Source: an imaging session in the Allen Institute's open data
# A visual cortex that answers in the gaps, and registers what the mouse misses

A picture appears for a quarter of a second and gives way to grey. One expects the primary visual cortex to respond to the picture and then fall quiet. In the patch of cortex described here, half of the cells that could tell pictures apart responded most strongly after the picture had gone. Averaged over flashes, three groups of cells responded in turn, and the last group was still signalling what had been shown as the next flash approached.

The mouse added two experiments of its own. It usually failed to report two of the eight pictures, although its cortex responded to both. And after fifty minutes it abruptly stopped working, whereupon the same flashes drove the same circuit with quite different timing.

## The circuit and the experiment

Excitatory neurons in layer 2/3 of the primary visual cortex receive input from layer 4 and from each other, and send their output to higher visual areas. They fire sparsely, under strong local inhibition. This session of the Allen Institute's Visual Behavior project followed 197 of them, 175 micrometres deep, in one adult female mouse. The cells carried the calcium indicator GCaMP6f and were imaged 31 times a second.

The mouse was head-fixed and free to run. A natural photograph flashed for 250 ms, followed by 500 ms of grey, over and over. Licking when the photograph changed earned water. The mouse knew the eight pictures, here called A to H, from 53 earlier sessions. One thing was new to the task that day: 172 repeat flashes were left out at random. The hour of task had five minutes of grey on either side, and the session ended with ten showings of a 30-second film.

While it worked, the mouse ran at an average of 23 cm/s. It reported 158 of 207 changes, typically after 380 ms, and licked at 5 of 30 sham changes.

"Activity" below means the summed size of a cell's calcium transients. These mostly reflect bursts, since imaging of this kind often detects fewer than one in ten single spikes (eLife 2021, PMC8060029). A group's "response" is its graded rise in fluorescence, in which the strongest cells count most. "Neuropil" is the mesh of axons and dendrites between the cell bodies, whose glow pools the signals of many neurons.

## Pictures set off a sequence that outlasts them

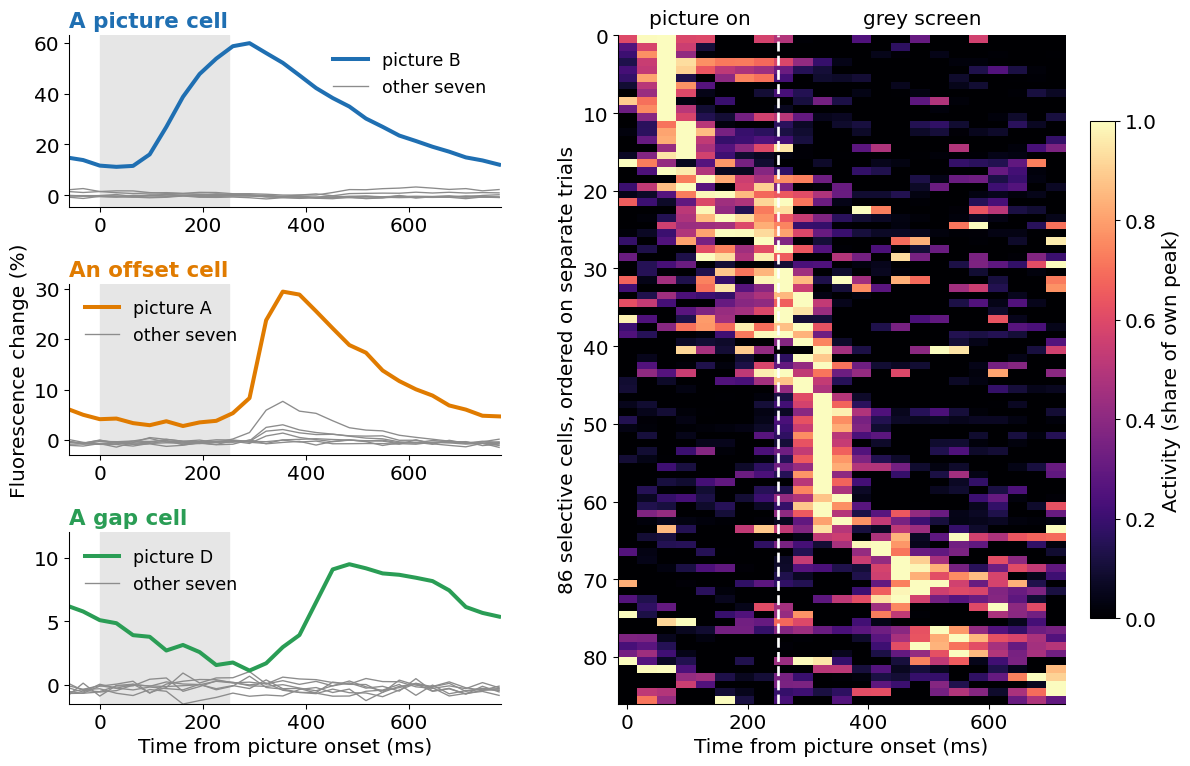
*Left: average responses of three cells, with the picture's presence shaded. Right: each selective cell's average response to its preferred picture, with the slow decay of the indicator removed.*

Of the 197 cells, 86 (44%) preferred some pictures over others, where chance would give about two. Each favoured a particular moment, and at that moment most of them, 71, had a clear response to just one picture.

Forty-two "picture cells" responded best while the picture was on, the earliest peaking about 65 ms after it appeared. Twenty-six "offset cells" fired in a tight volley about 70 ms after it vanished. Eighteen "gap cells" came later still, typically peaking 200 to 300 ms into the grey. The names mark divisions in a sequence, and are not known cell types. The sequence was repeatable: 72 of the 86 cells peaked within 65 ms of the same moment in two separate halves of the trials.

There was no sign that one group drove the next. All three gave transients on only about 4% of flashes, and a stronger response in one group did not foretell a stronger response in the following one.

The late signals were fresh rises in calcium, so a lingering indicator cannot explain them. Movement is an unlikely source too, although the mouse ran in time with the flashes, speeding up from about 29 to 35 cm/s in the gaps. Fifteen of the 18 gap cells stayed selective on lick-free flashes once running speed and brain motion were accounted for.

On single held-out flashes, the population identified the picture 66% of the time while it was on, 51% just after it vanished, and 27% in the last quarter second of grey. Chance is 12.5%, and the mouse's running pattern alone gave 19%. The code changed along the way. A readout fitted to the picture period scored only 23% at offset and 13% late in the gap.

The gap thus holds a faint trace of the last picture, carried largely by different cells from those that first responded. That trace was short-lived. When the next flash was omitted, the gap cells' selectivity was gone within about 0.9 s of the picture vanishing, and they gave no second burst on schedule.

The likeliest source of the offset volley is that a return to grey is itself a stimulus, with each local contrast stepping in the opposite direction. In keeping with this, 9 of the 14 cells that responded at both onset and offset preferred different pictures at the two moments. The slower gap response could be a rebound from inhibition or a neural afterimage. Both are guesses, and nothing here shows that the mouse used it as a memory.

## Seven cells dominate the task, but not the film

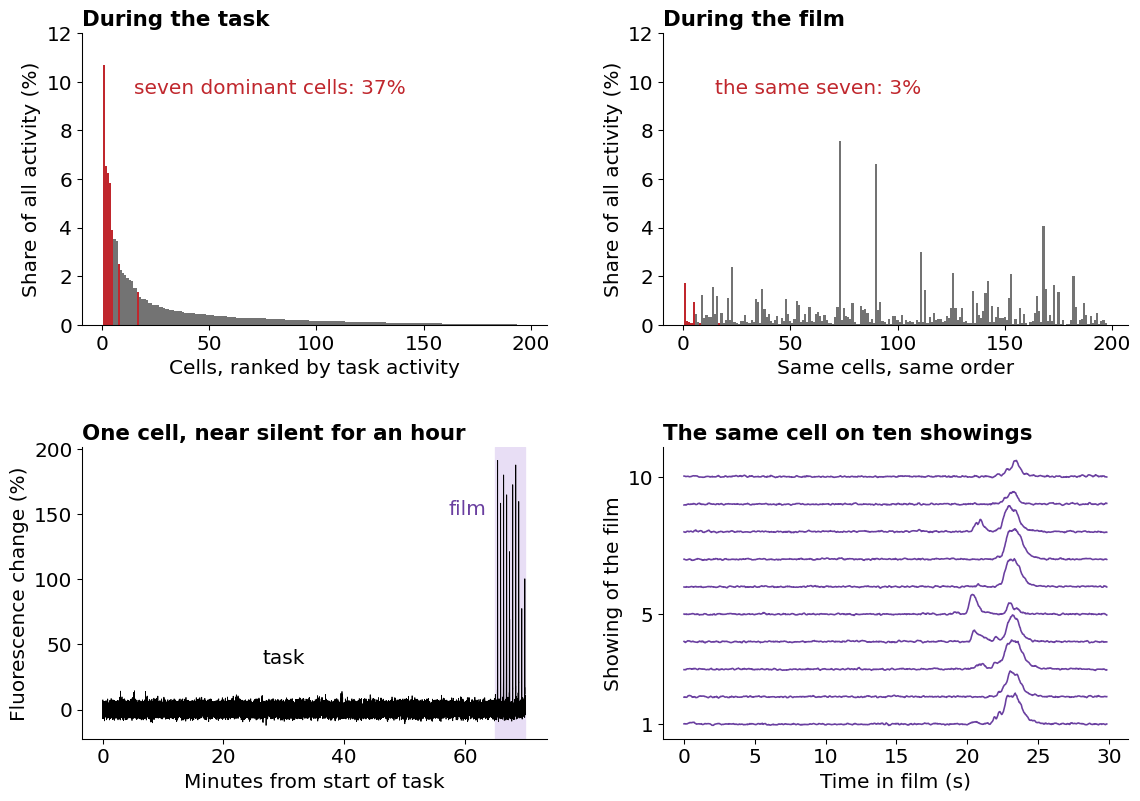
*Top: each cell's share of the population's activity during the task and the film, with the seven largest picture responders in red. Bottom: a cell that the task never engaged.*

The median cell produced a detectable transient about once every two minutes, and an average flash and its gap recruited only 2.5 of the 197 cells. Even among selective cells, the typical one gave a transient on just 3 to 4% of flashes of its preferred picture.

Seven cells stood out for the size of their responses, five picture cells and two offset cells. They gave transients on 38 to 83% of preferred flashes. Their average responses reached 26 to 61% above baseline fluorescence, against 17% for the next cell and about 2% for the typical selective cell. At each one's favoured moment, its second-best picture drew at most about a fifth of its best response.

Together these seven produced 37% of all activity while the mouse worked. They alone identified the picture on 70% of flashes, close to the 75% achieved by all 197 cells over the whole flash cycle. The other 190 managed 48%. The seven were not unusually bright at baseline, and the first 25 minutes alone picked out the same seven, which then supplied 39% of activity in the next 25.

They were not simply excitable neurons, however. During the film their share fell to 3%, about what any seven cells would be expected to have. Other cells took over, and total activity was three times that during work, or a little over twice that in the last minutes of pictures. Fifty-two cells followed the film closely, and they were drawn about equally from those selective for the pictures (24%) and the rest (28%). A cell's activity in the task said almost nothing about its activity in the film (rank correlation 0.05), though cells silent in both would have gone undetected.

One cell barely rose above noise for the whole hour of pictures. It then fired 23 seconds into the film on all ten showings, brightening by 134% on average. Two other cells brightened more than fourfold in the film's last half second. The film drove the population about equally whether the mouse ran or stood still.

Other work has found that a few strongly responsive neurons suffice to represent a natural image (Nature Communications 2020, PMC7018721), and that familiar pictures evoke less activity than new ones in this task (eLife 2020, PMC7043888). The probable mechanism is a high firing threshold, enforced by inhibition, that only a close match to a cell's inputs can cross. Eight still pictures offer few such matches and a film offers many. Whether training also strengthened the seven cannot be told from one day.

## The cortex responds to two pictures that the mouse misses

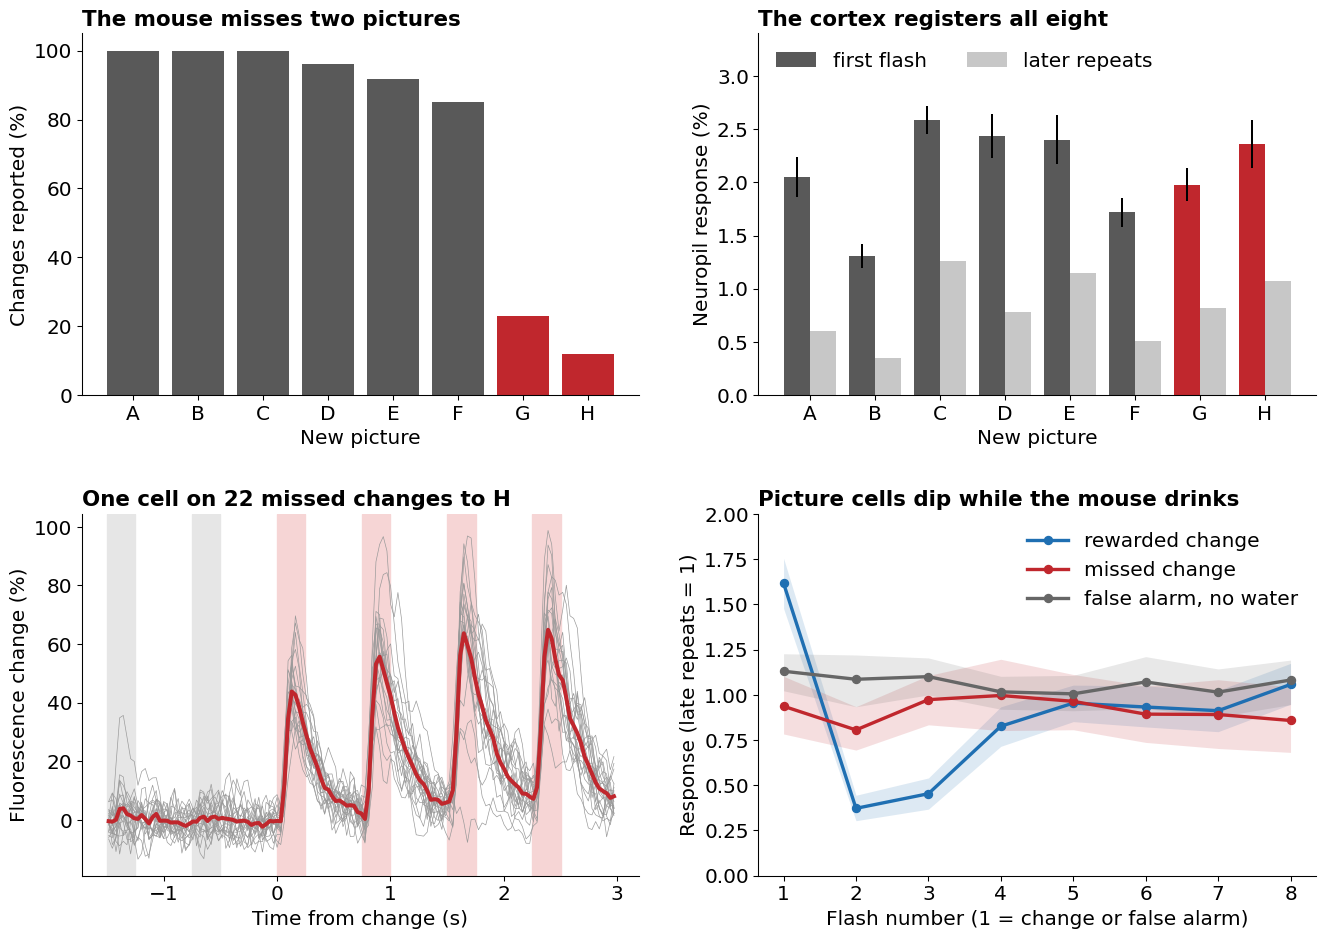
*Top: behaviour and neuropil responses for each picture while the mouse was working. Bottom left: single trials and their average, with flashes of H in pink. Bottom right: picture cells over successive flashes, with 95% intervals.*

The mouse's errors were far from random. It reported 149 of 156 changes to pictures A to F (96%), but only 9 of 51 changes to G or H (18%). This weakness was present in every third of the working period. It also ran in one direction only, for the mouse caught 43 of 44 changes away from G or H to the other pictures.

This patch of cortex had no matching blind spot. One of the seven dominant cells preferred H, and it fired on all 22 changes to H that the mouse missed. The population named the new picture correctly on 21 of those 22 trials, and on 14 of 20 missed changes to G. The neuropil brightened by 2.2% at changes to G and H and by 2.1% at changes to the others. For every picture this was at least twice the response to a repeat. Changes to A and D, which the mouse nearly always caught, evoked no more activity in these cell bodies than changes to G and H did on average.

Some evidence does point to a sensory contribution. In cell bodies, a change to G or H evoked 1.7 times the activity of a repeat, against 3.5 times for the other pictures pooled. The dominant H cell responded about 30% less to the first flash than to later ones, the only clear case among the seven. Largely because of it, picture cells as a group responded no more to a missed change than to a late repeat. For a given picture, transients were also somewhat larger on hits than on misses (p = 0.005), although graded fluorescence did not confirm this (p = 0.16).

So the identity of the missed pictures was available in layer 2/3, and so was a pooled signal that something had changed. A plausible guess is that later circuits gave these two pictures little weight, or treated them as a cue to hold back. The mouse also made fewer false licks during their repeats, on 3% of flashes against 11%. Lopsided errors are known in this task, and a model built on synaptic depression partly reproduces them (PLoS Computational Biology 2021, PMC8480767). A weaker change signal, here or elsewhere in the cortex, therefore remains a possible cause.

## What looks like adaptation is partly a pause to drink

The standard account of this task is that responses shrink as a picture repeats, so that a new picture stands out. The first step of that account held here. On rewarded changes, picture cells responded at 1.6 times their level on late repeats.

What followed was not a steady decline. Their response collapsed to 0.37 of the late-repeat level on the second flash and 0.45 on the third. It then climbed back to 0.95 by the fifth, although the picture had not changed. From there it held steady in the running mouse, at 0.99 even beyond the sixteenth flash. Gap cells were almost silenced on the second flash, at 0.03 of their usual response.

The trough coincided with the mouse standing still to drink. After missed changes, when it ran on, the second flash kept 0.81 of the late-repeat response. That comparison largely involves different pictures and cells. False alarms give a control for movement: they jolted the brain just as much, but brought no water, only a brief stop, and no trough (1.09). Nor did changes leave a reliable trough once the mouse had stopped working.

Comparing the first and second flash would suggest that these cells adapt by 77%. Comparing the first flash with the settled level gives about 38%. The lasting part probably reflects depression of the synapses that the picture uses. The extra, passing part probably reflects the loss of the boost that running gives to visual responses, perhaps with an effect of reward itself.

## When the mouse quits, the response moves to the picture's end

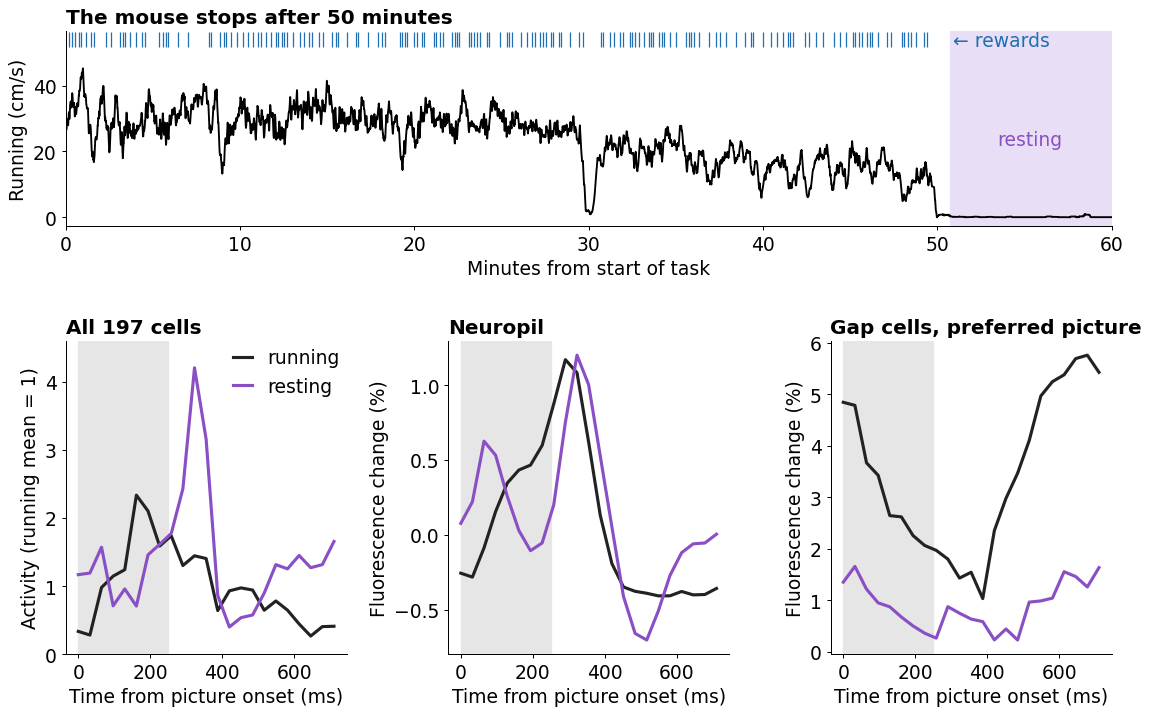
*Top: running speed and rewards. Bottom: responses to repeated flashes while running in the last 16 minutes of work, and during the rest that followed.*

Fifty minutes in, having drunk 1.1 ml, the mouse stopped running and missed all 53 changes in the last nine minutes. Its cortex did not go quiet. Overall activity matched that of the last 16 minutes of work, and was 1.4 times that on repeats during steady running, but it came at different moments.

Activity in the later part of the picture fell to 0.65 of its running level (95% interval 0.49 to 0.85), a loss that came almost entirely from the dominant cells. The volley after the picture vanished grew 2.2-fold (1.7 to 2.7) and became by far the largest event in the cycle. The neuropil, which had climbed throughout each flash, now gave two separate peaks about 260 ms apart, each followed by a trough. This shape appeared within a minute of the mouse stopping.

The three groups fared differently. Among cells identified from the earlier part of the session alone, picture cells kept 57% of their response and gap cells only 25%. Established offset cells were unchanged, at 97%, so the larger volley came from cells and pictures that had contributed little before. A readout fitted to the working cortex still identified 62% of flashes, down from 75%.

The gap did not lose its trace of the picture, though. Twelve cells were selective in the gap during rest, against 7 to 17 in equally long stretches of work, and only two of the twelve belonged to the original gap cells.

Stillness seems to account for much of the change. Brief unrewarded pauses during work also cut picture cells to about two thirds of their usual response and gap cells to about a third. The pupil lost about a quarter of its area at rest, but this only returned it to its size in the first minutes of running, when the neuropil had no such double peak. Slow drift of the tissue fits poorly with so abrupt a switch. Stillness, satiety and inattention arrived together, though, and cannot be fully separated.

Electrical recordings show that running shifts visual cortical neurons from transient to sustained firing and damps their oscillations (Nature Communications 2024, PMC11289260). Proposed causes include a switch in the thalamus from bursting to steady firing. This session suggests a further consequence: the animal's state helps decide which cells respond after a picture has gone.

## Missing flashes move the mouse more than the cells

These were the first omissions the mouse had ever met, yet its excitatory cells hardly marked them. While it worked, population activity during an omission did not rise reliably above the preceding grey (137 omissions, p = 0.7). At rest it roughly doubled towards the end of the long gap, on thinner evidence (28 omissions, p = 0.03).

Only three cells responded convincingly, and two of them did so almost entirely after the mouse had quit. The third built up slowly until the next picture cut it off. It fired on 15% of omissions against 2% of ordinary cycles, and more than during minutes of continuous grey. Inhibitory VIP neurons, which can release excitatory cells from other inhibition, are known to ramp in this way (eLife 2020, PMC7043888). This cell may be following them.

The mouse licked at only 2 of 60 omissions that fell in lick-free stretches. But it licked at 45 of 78 flashes that followed an omission (58%), against 9% of ordinary repeats, although the picture was the same and no water came. On those returning flashes picture cells responded 18% more than usual. For pictures A to F, the neuropil response lay about halfway between a repeat and a true change.

Synaptic depression predicts this error, and it has been seen in other mice (PMC8480767). On that account, an extra 750 ms of grey lets synapses recover, so an old picture arrives looking partly new.

## Responses grow over the working period

Thousands of flashes brought no visible fatigue. With the mouse running, picture cells responded about 40% more strongly in the last third of the working period than in the first. This should not be read as learning. Over the same time the mouse's average speed halved, the pupil widened where it could be tracked, and baseline fluorescence rose by 9%. The tissue also slid sideways by about two cell widths across the session, so the focus may have shifted as well. A change in arousal or a better view of the cells could each explain the gain.

All of this comes from one small patch of cortex, viewing one part of the screen, in one mouse. Within that patch, the stimulus largely decided which few cells responded, and the animal's state strongly shaped when in the flash cycle the population was active. A clear response to a new picture did not guarantee that the mouse would act on it.

